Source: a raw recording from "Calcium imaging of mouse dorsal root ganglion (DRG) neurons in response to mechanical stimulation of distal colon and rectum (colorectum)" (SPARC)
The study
The authors image calcium in dorsal root ganglion (DRG) neurons while stimulating the attached distal colon and rectum mechanically (distension, mucosal shear) and then chemically, to characterise colorectal afferents and map their locations in thoracolumbar and lumbosacral DRGs.

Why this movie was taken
It is one of many recordings across ganglia, mice and stimuli, not chosen for what it shows. It films the T13 DRG of a female mouse (18.5 weeks, zymosan group), live ex vivo and still connected to the colorectum. VGLUT2 sensory neurons express GCaMP6f (brighter when calcium rises). Only a small share of the neurons serve the colon. The stimulus, inferred from the file name, is probably graded distension (15 to 60 mmHg); onset times are not recorded. Top: widefield fluorescence, reduced in size. Bottom: the same field aligned, showing each spot's rise over baseline relative to its surroundings (black none, white 4%), lightly smoothed in space and time; it hides field-wide changes, and movement, focus shifts or debris can light it up. Rings or crescents there when tissue shifts are probably dust. 175 frames, 0 to 34.8 s, about 0.2 s apart (one in 12 of 2100 kept, so brief events can be missed). Scale unknown; the record's pixel size and frame rate do not fit this file.

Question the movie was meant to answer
Do any neurons in this ganglion change their calcium signal during the recording, and if so, where and when?

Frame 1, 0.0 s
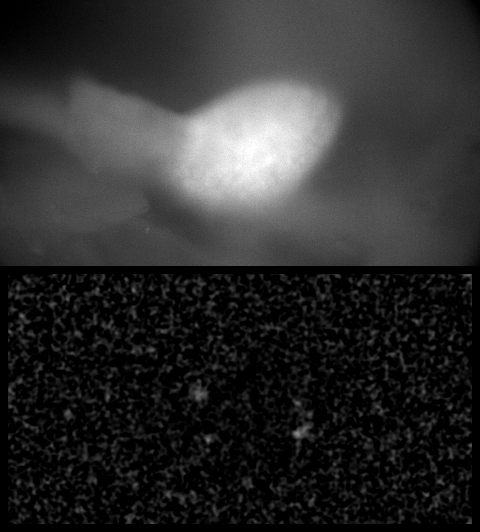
The T13 dorsal root ganglion holds the cell bodies of sensory neurons, packed into the bright oval, with the paler tissue tapering from one end probably nerve or root carrying their axons. Each neuron is pseudounipolar: one axon branch runs to a peripheral target, the other to the spinal cord. In a colorectal afferent, stretch of the gut wall opens mechanosensitive channels in the endings, and spikes travel up the axon. When spikes invade the soma, voltage-gated calcium channels open and GCaMP6f brightens within a fraction of a second, then dims as calcium is cleared. Distension, if that is the stimulus here, would therefore show as a few scattered somata lighting up, since most T13 neurons serve other tissues. Zymosan, used in other work to sensitise colon afferents, may have lowered their thresholds.

At the start the ganglion is largely quiet. VGLUT2 neurons glow together from resting GCaMP6f fluorescence, with single somata barely resolved. Three weak patches stand above baseline inside the ganglion: one near the tapering end, one along the lower margin and one toward the opposite side. They could be neurons with ongoing activity or calcium still falling from earlier firing, but slight focus or tissue shifts could also produce them, so one frame cannot decide.

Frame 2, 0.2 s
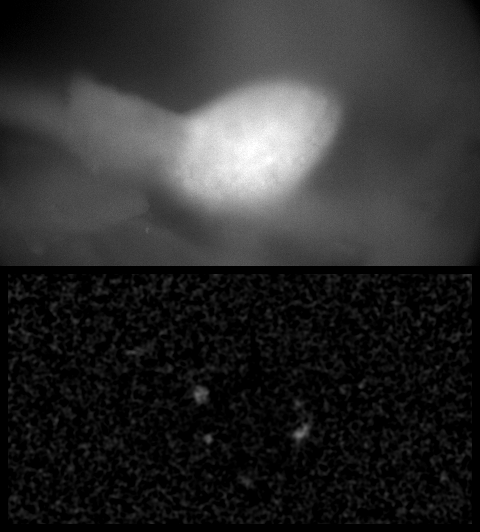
The ganglion has not visibly changed its activity: no new neuron lights up, and the same three patches hold their places at about the same strength. Their persistence makes random noise less likely, although light smoothing in time may link neighbouring frames. A soma that had fired before recording began could stay raised like this, because GCaMP6f and calcium clearance take several tenths of a second or more to return to rest, and ongoing spiking would hold it up longer.

The patch near the tapering end is now compact and round, as expected of a single cell body, and the smaller one below it is also compact. The patch on the far side is elongated along the ganglion's sloping edge, so a slight tissue shift could explain it as well as calcium could. Their sharper outlines mostly reflect less background noise, not rising calcium. Nothing yet ties any of them to the colon.

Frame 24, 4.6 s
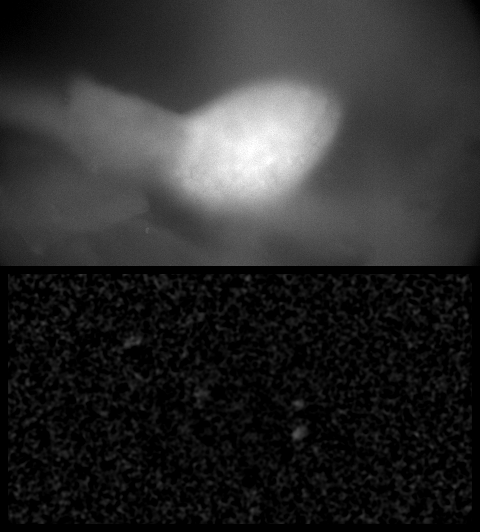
The ganglion is mostly becoming quieter, but one further candidate neuron fires briefly. The small soma along the lower margin brightens to a peak at 0.6 to 0.8 s, fades from about 1.6 s and is back near baseline by 2.4 s, while the round one near the tapering end dims gradually to under half its opening level by 4.6 s. The tissue holds still, and these separate time courses fit two cells. The slower fade outlasts GCaMP6f's own decay, so that soma was probably still firing at a falling rate, or clearing calcium slowly through membrane and ER pumps and mitochondria.

A compact spot right at the ganglion's far edge is faint at 1.0 s, becomes the strongest signal in the field at 2.6 s and is almost gone by 4.6 s. Its single-cell size, and a rise faster than its fall, suggest a short burst of spikes, although an edge position calls for caution. Just inside it, the third patch persists, somewhat dimmer and rounder, with a fainter compact spot beside it, perhaps another cell. A streak along the nerve edge flickers and changes shape, more like motion than axonal calcium. The sites do not rise together, so no distension response is evident.

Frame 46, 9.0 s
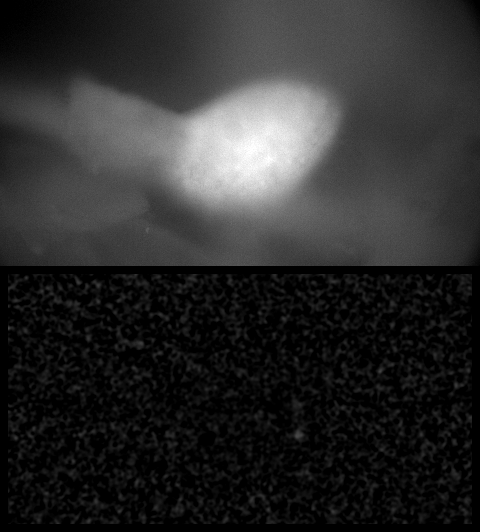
The ganglion stays near rest, and no neuron gives a strong, sustained calcium rise. The round soma near the tapering end, below half its opening level at 4.6 s, brightens weakly at 5.0 to 6.0 s, then sinks back by 7.6 s, as a short burst of spikes would do. The rise is under way before the nerve-edge streak flashes at 5.2 to 5.6 s, so that edge's motion is an unlikely cause. In another recording of this ganglion the same spot gives a very strong, compact transient, so it is probably a real neuron.

From about 5.8 s the whole field shifts very slightly, ganglion and surrounding tissue together. Other distension recordings of this ganglion show such shifts, held about 5 s, and two shear recordings do not, so this is probably the first and lowest pressure step; related work used 5 s steps (PMC6513768). The round soma's rise begins before it and fades during it.

On the far side, the larger spot dims, roughly doubles at 7.4 to 8.6 s and weakens again while the tissue is still displaced; its neighbour declines slowly. Irregular firing fits this better than a held stretch response.

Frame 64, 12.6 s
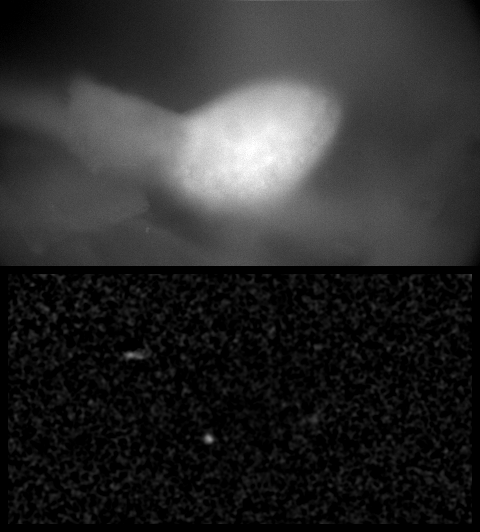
One soma near the tapering end now gives the clearest calcium rise since the opening frames, while the rest of the ganglion stays near rest. It is the small soma that was bright until about 2 s, not the round one that rebounded at 5.4 s. Apart from a faint flicker at 10.0 s it is dark until 10.6 s, climbs from 10.8 s, dips at 11.8 s and is brightest at 12.6 s. Its compact, fixed shape suits a single cell body, and a stepwise climb would follow if spike bursts add calcium faster than pumps remove it.

The tissue settles back at about 10.8 s, then shifts again at 12.2 to 12.4 s, farther than at 5.8 s, which probably marks a second, stronger pressure step. The soma was silent through nearly all of the first step and began rising more than a second before the second. Pressure therefore did not start this activity, though it could add to the climb that follows the shift. The nerve-edge streak also peaks at 12.6 s, but the soma appeared first.

The far-side spot fades into background, and a weak patch on the lower margin comes and goes around 11 s. With one cell active ahead of the step, spontaneous firing fits best.

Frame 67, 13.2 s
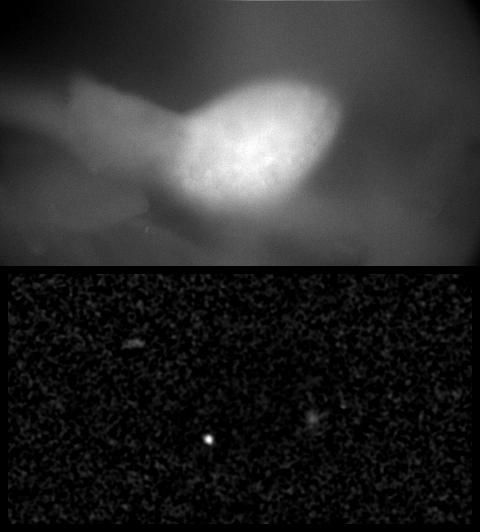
The soma near the tapering end is now driving its calcium up steadily, the clearest rise so far. Its GCaMP6f signal climbs from 12.6 to 13.2 s, nearing the 4% ceiling, while staying compact and fixed in place. Over the first 0.4 s the nerve-edge streak fades as the soma brightens, so that motion does not drive both. The neuron is probably firing repeatedly, so that calcium enters through voltage-gated channels faster than pumps and mitochondria remove it, and GCaMP6f's slow decay lets successive spikes add up. Its surroundings keep the same sharpness, so a focus change is a poor explanation.

On the far side, a new, broad, weak glow appears from 12.4 to 12.8 s, beside rather than on the spot that faded earlier. That could be a deeper neuron blurred by tissue.

The tissue stays displaced, so the probable second pressure step is still on. Two sites strengthening within its first second would fit stretch-evoked firing, but the soma was already rising before it, and the far-side glow starts with the shift itself, so movement could produce it.

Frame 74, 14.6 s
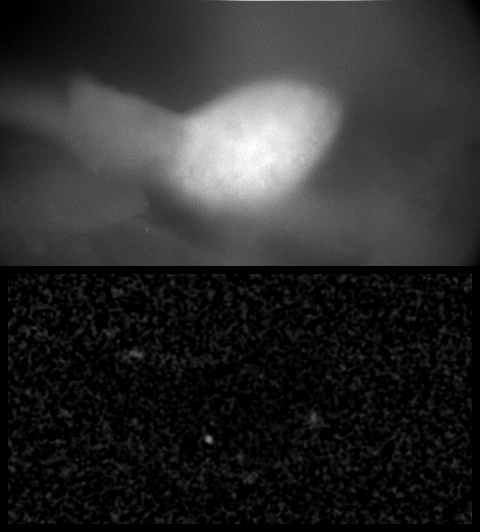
The soma near the tapering end has passed its peak and is now losing its GCaMP6f signal. It stays near maximum until about 14.0 s, then dims to less than half by 14.6 s without moving or spreading. This is the shape expected when a burst of spikes ends or slows: calcium entry falls, and membrane pumps, ER uptake and mitochondria bring calcium down over about a second.

The nerve-edge streak nearly vanishes at 13.4 to 13.8 s while the soma is still bright, and partly returns as the soma dims, so motion of that edge does not explain the transient. Sharpness around the cell barely changes, which argues against focus drift.

The far-side glow weakens only slightly, and a weak compact neighbour along the lower margin joins at about 13.4 s and persists. The soma's calcium falls while the tissue stays displaced, so if the second pressure step is still held, this neuron does not follow it. Spontaneous firing fits, but a rapidly adapting response cannot be dismissed: mesenteric afferents, confined to the splanchnic supply that serves thoracolumbar ganglia, often adapt rapidly to distension (PMC6288476).

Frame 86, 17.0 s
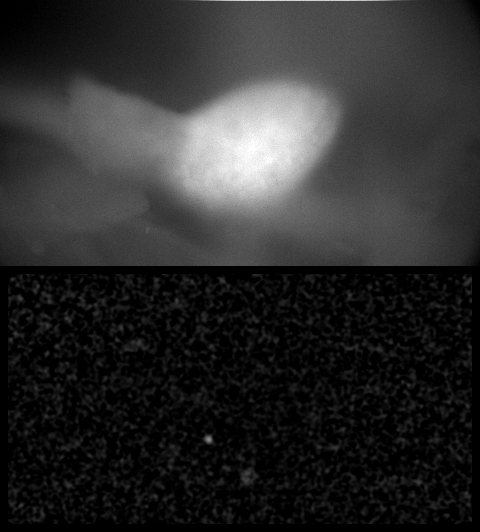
The soma near the tapering end has probably fired a second burst. It finishes its decay by 15.4 s, stays dark through 16.2 s, reappears at 16.6 s and by 17.0 s is about as bright as at 14.6 s, in exactly the same place. A return to baseline means calcium was cleared between bursts. The tissue stays displaced throughout, so the silence and the new burst both fall within one probable pressure step; this neuron looks intermittently active rather than held on by pressure. The nerve-edge streak peaks at 15.8 s, while the soma is dark, further evidence that the two are independent.

The weak lower-margin neighbour, raised since about 13.4 s, strengthens at 15.2 to 16.2 s and is nearly gone by 17.0 s. In other recordings of this ganglion the same spot also brightens, so it is probably a neuron. A more marginal, diffuse patch farther out on that margin strengthens by 17.0 s and is less trustworthy. The far-side glow lasts until about 16.4 s and is then lost. With steady displacement and no clear focus change, separate neurons firing out of step fits best, and none rises at the step and holds to its end.

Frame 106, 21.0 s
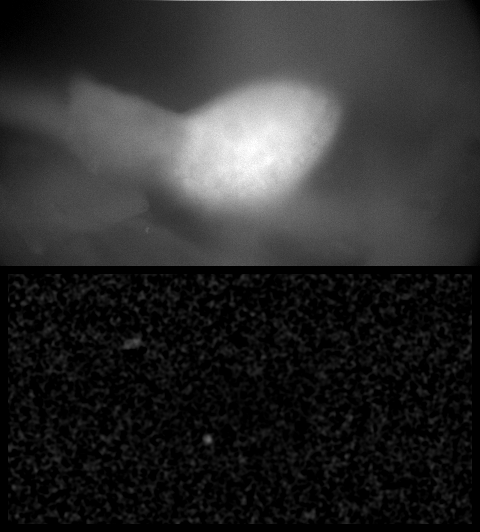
The soma near the tapering end is now staying active: its GCaMP6f signal is above baseline throughout these 4 s. It dips at 17.8 to 18.0 s, climbs to its strongest at 19.0 s, weakens by 19.6 s, recovers at 20.0 to 20.4 s and falls again by 20.8 to 21.0 s. Ongoing, uneven firing would do this, with new spikes adding calcium before pumps finish clearing the last load.

The tissue springs back at about 17.4 s and shifts again, farther, at 18.8 s, probably the release of the second pressure step and the start of a third. The soma stays active across the gap and is climbing by 18.2 s, before the new step, so its firing is not switched on by pressure. The nerve-edge streak is strongest at 18.0 to 18.2 s, in the soma's dip, and sharpness around the cell is steady, so neither edge motion nor focus drift explains the persistence.

The diffuse lower-margin patch fades by 18.4 s. A compact far-side spot flares at 17.6 to 18.6 s, peaking at 18.0 s, where the broader glow had been. It is confined to the gap between the two shifts, so it could be a neuron firing at release or simply tissue moved back into place.

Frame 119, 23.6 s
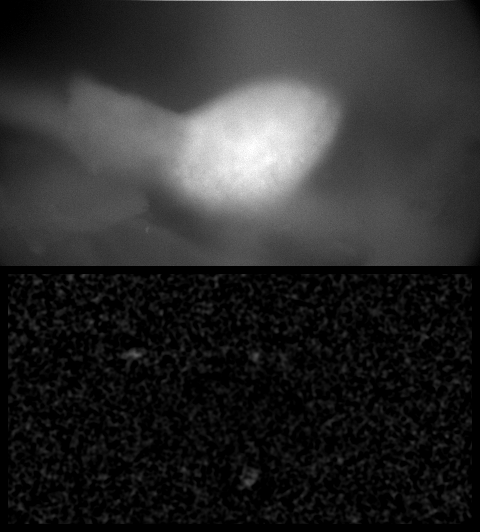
The soma near the tapering end fires another probable burst, then falls silent, ending the run of activity since 16.6 s. Its GCaMP6f signal jumps between 21.0 and 21.4 s, holds near peak until about 22.2 s, then decays to almost nothing by 23.4 to 23.6 s. A fast rise and slower fall is what spikes should produce: voltage-gated channels admit calcium within milliseconds, while pumps and buffers need a second or more to clear it. The nerve-edge streak is nearly absent at 21.4 s and returns at 23.6 s with the soma dark, again separating the two.

The tissue stays displaced to the end of this interval, so the burst begins more than two seconds into the probable third pressure step and ends before the tissue returns. That timing does not follow the pressure.

A broad, ragged patch emerges at the lower margin from about 23.2 s; its uneven outline at the ganglion's border suggests movement or dust. A weak spot near the opposite edge is present from about 21.8 s and strongest by 23.6 s. Other recordings of this ganglion show strong transients at that same place, so this one is probably a neuron firing weakly.

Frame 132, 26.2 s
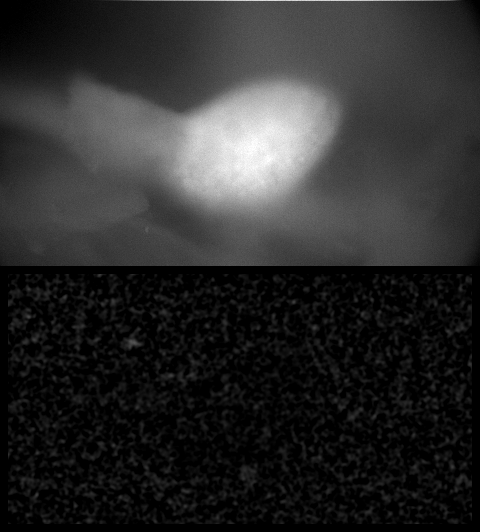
The ganglion is in a quiet phase, even though the strongest push on the tissue arrives within it. The field springs back at about 23.8 s and at 25.2 to 25.4 s shifts farther than at any earlier time, probably the release of the third pressure step and the start of a fourth, the highest. The soma near the tapering end stays at baseline through both changes, to 26.2 s, its longest silence since about 10 s. No other soma switches on in the first second of the new step. Sparse single spikes could still add too little calcium to detect, and a slow recruitment would come later.

The ragged lower-margin patch stays in place, weak, uneven and at times ring-like, until about 25.8 s and has weakened by 26.2 s. It spans both the release and the new shift, so it does not follow pressure; without a burst-like rise and decay, dust or a blurred deeper structure at this steep border is likelier than a neuron. The spot near the opposite edge dims by 24.8 s, returns faintly at 25.2 s and is gone by 26.0 s. The streak flickers and ends displaced, as an edge carried by the shift would.

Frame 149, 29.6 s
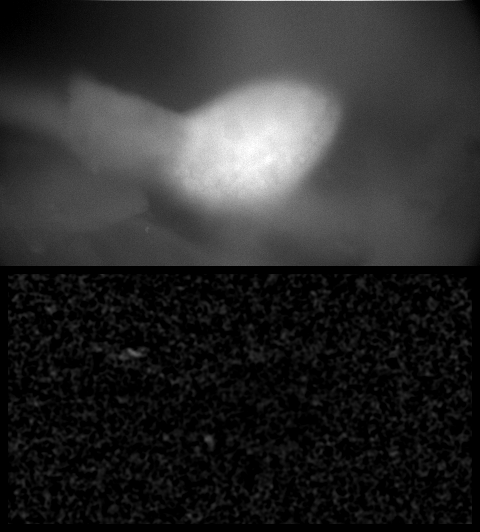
The soma near the tapering end ends the quiet phase with a weak calcium rise. A marginal, smeared flicker passes at 26.4 to 26.8 s, then a compact spot appears at 28.4 to 28.6 s, peaks at 29.2 s and is already fading at 29.6 s. It sits in exactly the place of the intermittently active soma, silent since about 23 s. The signal is less than half of that soma's peak near 13 s, as expected if only a few spikes admitted calcium.

The tissue remains in its largest displacement throughout, so the soma stayed essentially silent for about 3 s of the probable highest pressure step before this rise. A neuron driven directly by that pressure would be expected to respond near its onset.

The nerve-edge streak vanishes at 28.4 s and returns strongly with the spot at 28.6 to 29.0 s, so a shared movement could contribute. Yet the streak was also present at 28.0 s without the spot, and it changes shape while the spot stays put. The ragged lower-margin patch is gone by about 27 s. With one weak soma and no group rising, a distension response remains unsupported; sparse spontaneous firing fits better.

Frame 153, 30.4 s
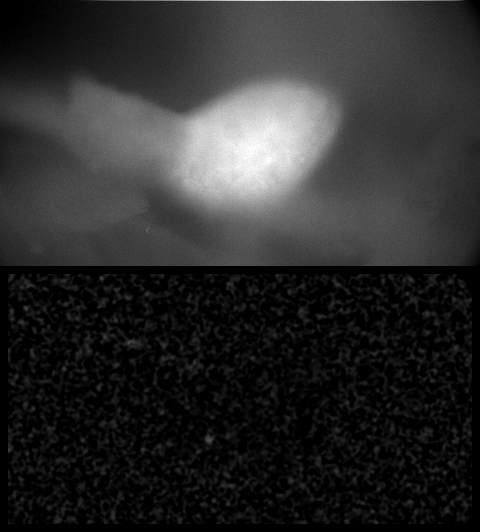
The neuron toward the tapering end probably keeps a low, uneven level of activity, with no further build-up of calcium. Its weak GCaMP6f signal sinks to about two-thirds of its 29.6 s level at 29.8 to 30.0 s, then returns in the same place at 30.2 s and holds to 30.4 s, no brighter than before. A few extra spikes could refill calcium just as pumps clear the last load, although the dip is barely larger than the background flicker.

Between 30.2 and 30.4 s the whole tissue springs back from its largest displacement, probably the release of the fourth pressure step. The soma's signal neither drops nor jumps with it. The small recovery at 30.2 s comes just before the return, so that movement is unlikely to cause it. The nerve-edge streak also weakens at 30.0 s and partly returns, which keeps a brief local movement possible. Sharpness along the lower margin does not clearly change. No other neuron joins as the step ends, so nothing here supports a distension response.

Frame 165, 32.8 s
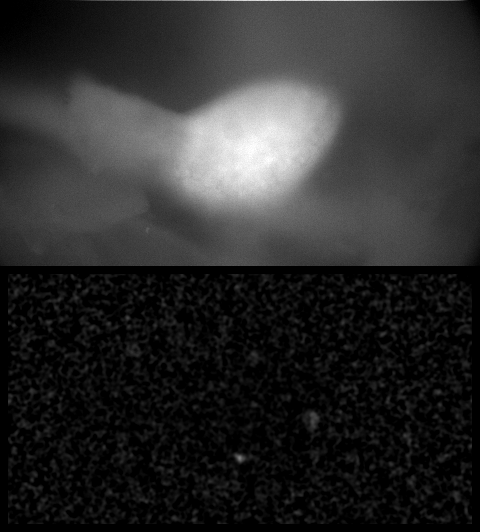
Several neurons become active within about 2 s of each other, the most varied activity so far, and they do so after the tissue has returned from its last displacement. The soma near the tapering end gives a short burst: its GCaMP6f signal peaks at 30.8 to 31.0 s and is low by 31.6 s, with only a faint return near 32.2 s. A compact neighbour along the lower margin starts before that burst has faded, is clear by 31.0 to 31.2 s and keeps rising to 32.8 s, probably through continued firing. A broader far-side spot emerges at 32.2 s and holds to 32.8 s. Both lie where weaker signals were seen near 13 to 16 s, so they are probably the same sites active again.

These two remain when the nerve-edge streak, strongest at 32.2 to 32.4 s, disappears, so that motion does not explain them. The spot near the opposite edge rises and fades with the streak, though its site also brightened near 23.6 s.

Rising stretch recruiting afferents with different thresholds is an unlikely cause, because the probable pressure step ended at about 30.3 s and the tissue now stays put. Independent spontaneous firing fits best; staggered responses to release are possible.

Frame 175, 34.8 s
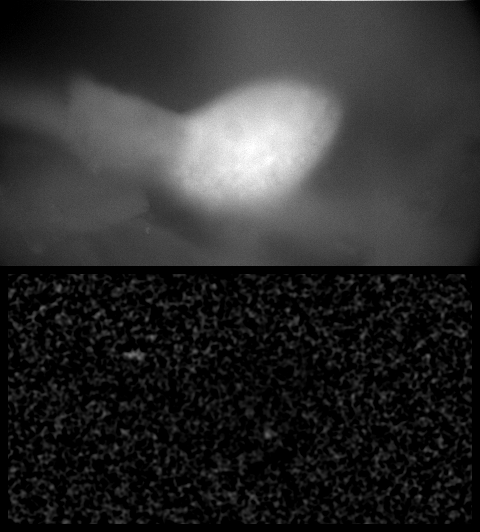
The ganglion ends the recording without building a shared response, as its active sites swap rather than add up. The lower-margin neuron is still raised at 33.4 s and mostly faded by 33.8 s, while the far-side one fades more slowly and is nearly lost by 34.4 s. The soma near the tapering end reappears at 33.4 s, peaks at 33.8 s and is nearly gone by 34.2 s, a brief, weak burst. A small spot deeper inside the ganglion appears at 34.4 s and is strongest at 34.6 s; the same place also brightens in other recordings of this ganglion, so a neuron is possible, but the recording ends before it can decay.

The tissue stays put, and a slight loss of sharpness toward the end is too small to explain the turnover.

Overall, the soma near the tapering end remains the best-supported active neuron, strongest near 13 s and intermittent otherwise. The whole-field shifts suggest four pressure steps at about 5.8 to 10.8, 12.4 to 17.4, 18.8 to 23.8 and 25.3 to 30.3 s. This soma fires before, between, during and after them, so spontaneous firing fits it better than distension; its link to the colon is untested.

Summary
The T13 ganglion houses pseudounipolar sensory neurons. Spikes that reach a soma open voltage-gated calcium channels, and GCaMP6f brightens until pumps, ER and mitochondria clear the calcium. Most of the ganglion showed no local rise. Three weak patches stood above baseline at 0 s. The round one near the nerve faded over about 10 s with a rebound near 5.4 s, the far-side one faded with a rebound near 8 s, and the small one was gone by 2.4 s. A compact far-edge spot flared at 2.6 s. The small soma toward the tapering end then became the main active cell: it rose from about 10.8 s, peaked near 13.2 s and was dark by 15.4 s, was active again from 16.6 to 23 s, and gave weaker bursts at 28.6 to 31.4 s and 33.4 to 34.0 s. A lower-margin neighbour was raised at 13.4 to 16.6 s and 31 to 33.6 s, and a far-side site at 12.6 to 16.4, 17.6 to 18.6 and 32.2 to 34 s.

The whole tissue also shifted slightly and held, at about 5.8 to 10.8, 12.4 to 17.4, 18.8 to 23.8 and 25.3 to 30.3 s, by growing amounts. This probably marks four pressure steps.

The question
Largely answered for local changes. One neuron very probably changes its calcium: the small soma toward the tapering end, with its clearest transients at 10.8 to 15.4 s and 16.6 to 23 s, compact and fixed in place while the nerve-edge streak varies independently. The round soma (0 to 10 s), the lower-margin site and the far-side site are probable neurons, since the same places brighten in other recordings of this ganglion; the far-edge flash at 2.6 s and the deep spot at 34.6 s are possible ones, and the ragged lower-margin patch (23 to 26 s) is probably not a cell.

No local signal follows the inferred steps. The best soma is active in about half the frames both inside and outside them, and it also fires in the two shear recordings examined. No group rises together and holds. Distension sensitivity and a colonic target are therefore not shown, though a brief or very weak response could be missed. Average ganglion brightness falls slowly by about 1% after the first frame, as does the background, so there is no ganglion-wide rise.

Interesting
1. The best soma fires in apparent bursts separated by silences of about one to seven seconds, unrelated to the inferred steps. I am fairly confident of the intermittency, but not its cause. It could be spontaneous activity, which in other work occurs in inflamed animals and is silenced by blocking the nerve (PMC11017743), or an afferent following slow gut contractions. Analysing all 2100 frames, filming the gut and blocking conduction would separate these, as would saline-treated mice.

2. The tissue shifts may act as a hidden record of the stimulus. They recur in four distension recordings of this ganglion, not in the two shear ones, and last about 5 s, as in a related protocol (PMC6513768). Confidence is fairly high; a logged pressure trace would test it.

3. Lower-margin and far-side sites rise one after another at 31 to 33 s, after the last probable step has ended. Independent firing is the simplest reading, but responses to release are possible; confidence is low. Repeated steps with a logged onset would test it.

4. A small round area inside the ganglion looks darker than its surroundings throughout. It could be a VGLUT2-negative or poorly expressing neuron, a vessel or dust. Confidence is low: it lies in the same place in the other recordings, and the tissue shifts are too small to settle whether it moves with the ganglion. Moving the ganglion farther, and staining for neurons and vessels, would identify it.

